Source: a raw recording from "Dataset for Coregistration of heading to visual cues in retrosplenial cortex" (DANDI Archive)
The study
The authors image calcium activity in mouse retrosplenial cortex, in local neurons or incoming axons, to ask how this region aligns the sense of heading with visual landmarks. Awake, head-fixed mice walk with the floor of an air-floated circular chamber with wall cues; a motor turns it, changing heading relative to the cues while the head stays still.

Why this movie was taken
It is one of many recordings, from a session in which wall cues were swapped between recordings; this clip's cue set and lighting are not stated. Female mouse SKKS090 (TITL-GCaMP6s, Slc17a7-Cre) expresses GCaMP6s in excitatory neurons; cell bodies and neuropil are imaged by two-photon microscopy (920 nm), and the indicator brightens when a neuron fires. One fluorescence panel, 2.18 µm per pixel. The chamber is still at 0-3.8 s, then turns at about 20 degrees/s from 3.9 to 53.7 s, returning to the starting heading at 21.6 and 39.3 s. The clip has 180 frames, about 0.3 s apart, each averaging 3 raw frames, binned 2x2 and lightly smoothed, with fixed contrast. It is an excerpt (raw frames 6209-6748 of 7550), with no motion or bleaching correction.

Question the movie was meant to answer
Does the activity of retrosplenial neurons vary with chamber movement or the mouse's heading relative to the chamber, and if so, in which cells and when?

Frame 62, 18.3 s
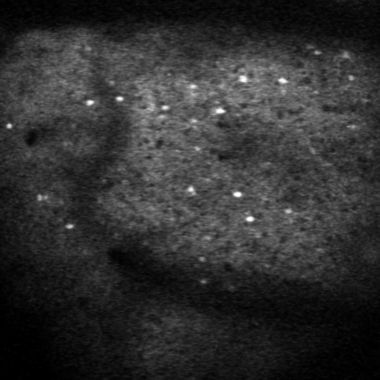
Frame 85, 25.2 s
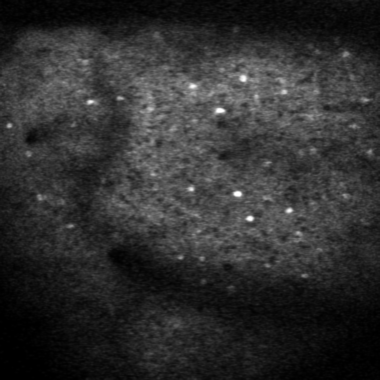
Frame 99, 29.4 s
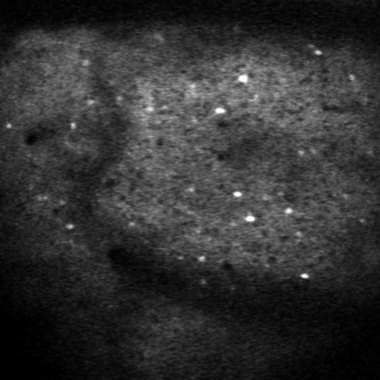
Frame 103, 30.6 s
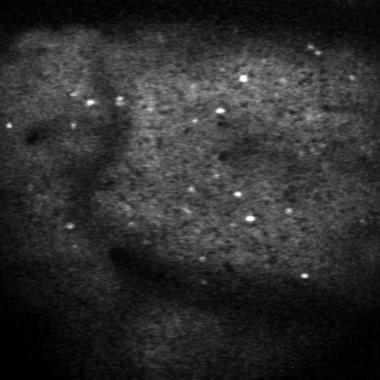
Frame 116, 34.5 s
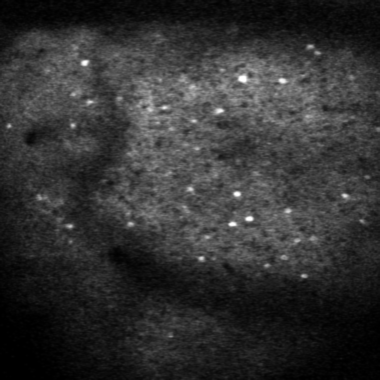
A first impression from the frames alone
Two upper-central neurons are active in the same heading window on laps 1 and 2, then lose the pattern at the 40 s burst. Seen in the sheets: the soma nearer the shadow is bright at 16.8-19.8 s, weak at 21.3 s, not evident in the frames shown from about 22.8 to 33.6 s, and back at 34.5-38.1 s. Those windows are close to 17.7 s apart, one turn, at about 262-330 degrees. The weaker neighbour is visible around 13.8-19.8 s, lost for most of 21-29 s, and visible again around 30.6-38.1 s. The close-ups at 18.3 and 36.6 s, both near 293-305 degrees, share more active cells than either does with 27.6 s. From the joint event near 40.5 s the first cell stays on at nearly all headings to the end. The notes reject heading mainly by comparing 18.3 with 53.7 s, after both bursts. Inference: a weak heading or cue response in a few cells may have been overridden by a state change, which whole-clip, whole-population similarity could dilute. With many cells and two windows, chance recurrence remains likely enough to need testing.

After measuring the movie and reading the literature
One cell repeats twice; heading tuning remains unproven
One mouse brain cell lit up at nearly the same chamber angle on two successive turns and then stayed on, but its supposed partner did not follow that pattern, and two turns are too few to tell a sense of direction from coincidence.

A neuron in retrosplenial cortex that fires whenever the mouse faces one part of its surroundings is a heading cell; the paper behind this movie finds that about one cell in seven does so when the chamber turns around a fixed head. The finder proposed two such cells that lost their preference during a burst. One of the two behaves as described. The decisive test, tuning over many laps, cannot be run: there are two complete laps, and the third stops just where the window begins.

The first cell is real. It switches on after 246 degrees of turning on lap 1 and 266 degrees on lap 2, is almost silent between, restarts near 39.9 s and stays on. Its outline is the same soma each time, its surroundings are flat, and motion is small. The second cell brightens at about 6 s, long before the window, and stays up for most of lap 1. Matched moments across the field resemble each other no more than the opposite moment does.

Is the first cell a heading cell? Its lap-to-lap match ranks seventh of 60 circular shifts, and two random bouts would align this well 7% of the time, before allowing for picking the cell by eye. But the test is weak for a variable cell, and the field leans the other way: eight of 209 regions match as well as this cell at zero offset, against at most four at distant shifts, and a wider excess survives removal of motion and slow trends. That excess shrinks when global brightness is removed and sits mainly in one sector, as one shared episode or one striking cue would produce. An earlier correction that seemed to abolish the cell's match proved too severe.

Another recording from this mouse overlaps the same tissue, and the same soma can be found. There its bouts fall at about 303 degrees on lap 1, 136 on lap 2 and almost none on lap 3. Changed cues could rotate a preference but should not scatter it between laps.

The claimed loss is untested: we see added firing elsewhere, not a missing response. The 40 s event is small, nine onsets; the large one is at 51 s. Averaging of three raw frames could not create bouts lasting seconds.

My commitment: chance or state-linked bouts 52%, a weak heading or cue response 43%, artefact 5%. Heading cells here are the source paper's own result, and less stable direction tuning in this area is known. Any cause for the switch at 39.9 s remains unmeasured.

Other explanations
1. Weak, jittery heading or cue response in A and a small co-active group, about 43%. For: onsets 20 deg apart on 2 of 2 laps; the zero-offset excess, 8 of 209 against at most 4, surviving motion and time-trend removal; 14.2% heading cells in the paper. The single-cell test has little power: a simulated cell with 20 deg jitter passes only 31% of the time, with 6 deg 85%. Against: no repeat within rec_16005556, where coherent remapping would shift a preference but not scatter it between laps; shrinkage when global means are removed; late firing at all headings.

2. State change overriding a heading code at 40 s, about 8% (nested in rival 1). For: A switches on among 9 ROIs with onsets at 39.9 s (median 3). Against: window never revisited; the 15 recurring ROIs still correlate between laps 2 and 3 at 0.24 (null -0.04, SD 0.22), so the group shows no clear loss; sustained steps at 40 s (25 up, 21 down of 209) are no more numerous than at 30 or 35 s.

3. Imaging artefact, about 5%. For: the field shifts slightly near 34.5 s; 3-frame averaging, binning and smoothing could merge neighbours, and no focus control exists. Against: stable soma footprint, flat local neuropil, no clipping, steps far above noise, image shift explains only 5-11% of A's variance.

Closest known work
Nearest, opened: PMC10082791, the source. Same: repeated firing at one heading in a minority of RSC cells. Differs: averaged over many turns; no within-recording loss described in the passages read. Left as new: only the switch of 1 cell at 39.9 s to firing at most headings, cause unknown.
PMC10932540 (opened): 12% of mouse RSC units are head-direction cells; preferred directions are less stable in RSC (r=0.79) than in anterodorsal thalamus (0.93), and can drift in darkness. Same: variable RSC direction tuning. Differs: tetrodes, a different set-up, drift rather than abrupt all-heading firing.
PMC7064342 (opened): RSC landmark responses in head-fixed mice, more robust during active task execution. Same: behaviour affects landmark coding. Differs: linear virtual track, no heading.
PMC10328512 (not opened; abstract only): network model of navigational remapping with context, including behavioural state.

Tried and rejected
B as a partner cell: rejected, active through most of lap 1. Special similarity of 18.3 and 36.6 s: rejected. Motion or clipping as cause of A's two bouts: rejected. The call-28 regression as evidence against heading: withdrawn after a check. Population-vector lag curve: not decisive; after quadratic detrending it has a local peak at 17.7 s (0.12) but a higher one near 23 s (0.17). Positive controls: simulated low-jitter cells are detected; rec_16005543 laps 2-3 give mean r 0.38 at zero offset, best at 18 deg; rec_16005539 gives a sharp 192-deg recurrence, possibly a repeated two-cue wall (inference). Following the recurring group into rec_16005556: only 3 of 15 matched, too few to judge.

